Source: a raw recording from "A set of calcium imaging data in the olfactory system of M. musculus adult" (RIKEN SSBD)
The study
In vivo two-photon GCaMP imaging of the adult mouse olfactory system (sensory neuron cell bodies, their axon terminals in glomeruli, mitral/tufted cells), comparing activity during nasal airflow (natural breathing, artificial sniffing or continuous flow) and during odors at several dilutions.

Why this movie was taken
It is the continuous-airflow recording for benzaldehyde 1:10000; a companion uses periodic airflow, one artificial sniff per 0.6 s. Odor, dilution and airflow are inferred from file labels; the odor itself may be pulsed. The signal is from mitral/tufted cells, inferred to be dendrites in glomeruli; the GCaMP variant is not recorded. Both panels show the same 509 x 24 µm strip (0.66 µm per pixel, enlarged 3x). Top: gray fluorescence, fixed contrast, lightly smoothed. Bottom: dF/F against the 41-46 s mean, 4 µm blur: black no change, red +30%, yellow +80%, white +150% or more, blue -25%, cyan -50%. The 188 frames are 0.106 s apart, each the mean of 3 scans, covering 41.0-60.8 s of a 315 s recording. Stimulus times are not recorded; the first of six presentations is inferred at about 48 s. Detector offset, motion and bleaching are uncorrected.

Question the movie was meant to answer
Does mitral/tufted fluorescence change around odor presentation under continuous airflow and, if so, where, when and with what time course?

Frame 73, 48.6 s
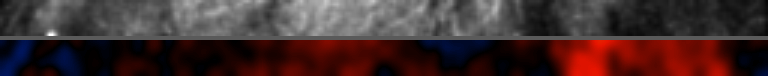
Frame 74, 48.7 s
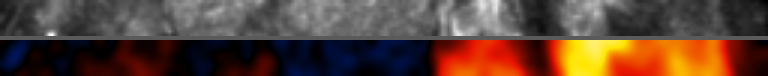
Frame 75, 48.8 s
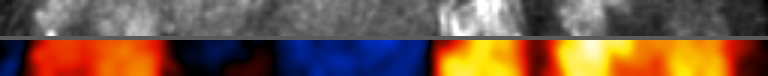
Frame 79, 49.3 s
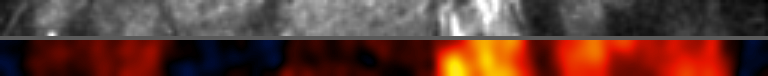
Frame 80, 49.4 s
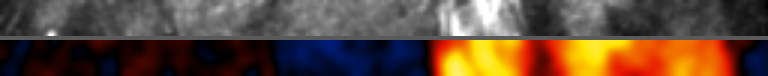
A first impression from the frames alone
Central tuft peaks lead each odor wave at about the same interval, with a third peak and no third wave. Seen: central tufts are high at 48.6 s (+8%), 49.2-49.3 s (+5%) and 49.9-50.0 s (+17%), about 0.6-0.7 s apart. The recruited glomeruli peak at 48.8-48.9 and 49.5-49.6 s, about 0.2-0.3 s after the first two. The third central peak has no odor wave after it. The notes read the central dips as lateral inhibition and the last rise as release or rebound. Alternative inference: the central glomerulus follows airflow in the companion, so its peaks could mark residual breathing or flow pulses that carry odor in, with odor gone by the third. Inhibition could then deepen the troughs without setting the rhythm. Three cycles are few, and central swings of this size also occur outside odor.

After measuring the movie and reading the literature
Central glomerulus dips during each odor wave
In one odor presentation under steady airflow, a central glomerulus dimmed during both of the two waves in which its neighbours brightened, so its apparent 'leading' peaks are better read as the gaps around those dips; the cause is untested, and the dip-by-dip pattern was not seen in the one companion movie.

First, the limits. Whether the central lag is stable over six presentations cannot be tested: the file has one, and no respiration, pressure or odor trace exists. In the one companion, wave-by-wave antiphase is absent from the raw trace (r=+0.08).

Mitral/tufted tufts in several glomeruli respond in two waves about 0.64 s apart. The reader noticed that the central glomerulus is bright before each and once after. The peaks are in the pixels: 48.62, 49.22 and 49.96 s, against R2/R3 peaks at 48.86 and 49.50 s, without a third wave. 'Leading' is a poor description. At the first central peak the far tissue is already up by 64-98%. An equal lead arises in 10% of shifted traces, and one of sixteen non-odor peaks exceeds the third.

The better description is dips with 2 of 2 waves: r=-0.80, or -0.93 within the response, at zero lag. Phase-randomized traces give p of 0.003 or less in five of six windows; the widest window fails (0.055). With lag free, circular shifts give 12% and phase randomization 0.0005-0.29. The dips are only modestly deeper than baseline ones, -16.9 and -18.6% against -15.9% over three frames.

Suppression as such repeats: in the companion the center averages 38.5 points below its sniff cycle, both sniff peaks are depressed, and it resumes at ordinary height without overshoot. There it looks sustained with a damped rhythm, and the dark end is suppressed too. A third central peak without a wave needs no rebound.

Residual flow pulses are not supported: 5-7% of central power is near the sniff rate, against 90-92% in periodic flow, and non-odor central peaks are not followed by recruited activity. Rat bulb field potentials also lacked a slow rhythm in continuous flow.

Processing: three-scan averaging (0.106 s) hides lags under about 0.1 s; blur could mix neighbours but would make the center rise, not fall; the display floor and R1 clipping distort amplitudes, not the presence of dips. The 20 s excerpt of one presentation is the main weakness, and uncorrected motion is small in sampled odor frames.

The cause is untested. Lateral inhibition is familiar, but suppressed mitral/tufted calcium nearly always came with suppressed glutamate in PMC8059884, the nearest paper opened. Coexisting excited and suppressed glomeruli are known. The probable source, Iwata et al. 2017, was seen only as a citation.

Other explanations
1. Residual breathing or flow pulses drive both rhythms (about 10%). Against: 5-7% of central power at 1.4-1.8 Hz versus 90-92% in the companion; 16 of 16 non-odor central peaks pooled give no average recruited rise, and no positive baseline cross-correlation exceeds 0.12 at positive lag within R1-R3 or L1. For: two-wave spacing of about 0.64 s resembles the companion's 0.54-0.64 s, which pulsed odor would also give. Respiration, pressure and odor concentration were not recorded.

2. Coincidence of irregular spontaneous central activity with two waves (about 15%). For: ordinary peak heights, equal lead by chance in 10%, shallow dips, failure in the widest window. Against: lag-0 p of 0.003 or less in five of six windows.

3. Loss of excitatory input to the central glomerulus rather than lateral inhibition: a version of the best explanation that these data cannot separate; PMC8059884 favors it.

4. True rebound at the third peak (about 10%). Similar peaks occur without odor, and the companion has no overshoot.

5. Optical, electrical or processing artefact (about 5%). Bleed-through would be positive; L2 and gap do not dip. A droop confined to the center is unlikely but was not tested in raw scan lines.

Items 3 and 4 overlap with the best explanation and are not added to it.

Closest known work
Nearest: PMC8059884 (passages opened), suppressive mitral/tufted calcium responses with glutamate imaging. Same: odor suppression in mitral/tufted signals. Differs: attributes it mostly to reduced glutamate input; no steady-flow comparison in the passages read. What is left as new is only the two-wave antiphase under steady flow, in one presentation.

PMC11908152 (passages opened): two-photon imaging of mitral/tufted glomeruli in awake mice. Same: excited and suppressed glomeruli together. Differs: across concentrations, not wave by wave.

PMC3027679 (passages opened): rat bulb. Same: continuous flow gave no slow rhythm. Differs: electrophysiology, no comparable imaging.

PMC12236928 (passages opened): excitability at sniff start, then odor-evoked inhibition. Differs: optogenetic probing.

PMC6367436 (passages opened): lateral inhibition from a handful of glomeruli. Differs: recordings with light stimulation.

PMC3610170 (passages opened): mitral/tufted dynamics follow sniffing; no matching lead in the passages read.

PMC12506969 (passages opened): summarises the probable source.

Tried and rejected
Central peaks as pacemaker or flow marker: no shared baseline rhythm or peak-triggered recruited rise. Rebound: no height excess, absent from companion. Companion residual r=-0.92 as proof of wave-by-wave inhibition: scaled sniff plus offset fits better, and raw antiphase is absent. Counting companion cycles by fixed 0.6 s bins: 1 of 33 maxima negative, but the bin edge admits recovery after the second wave, so peaks were counted instead. Detector droop and bleed-through: unlikely. L1-center anticorrelation outside odor: p 0.14 before and below resolution after, but the control gap is flagged too, so not pursued.

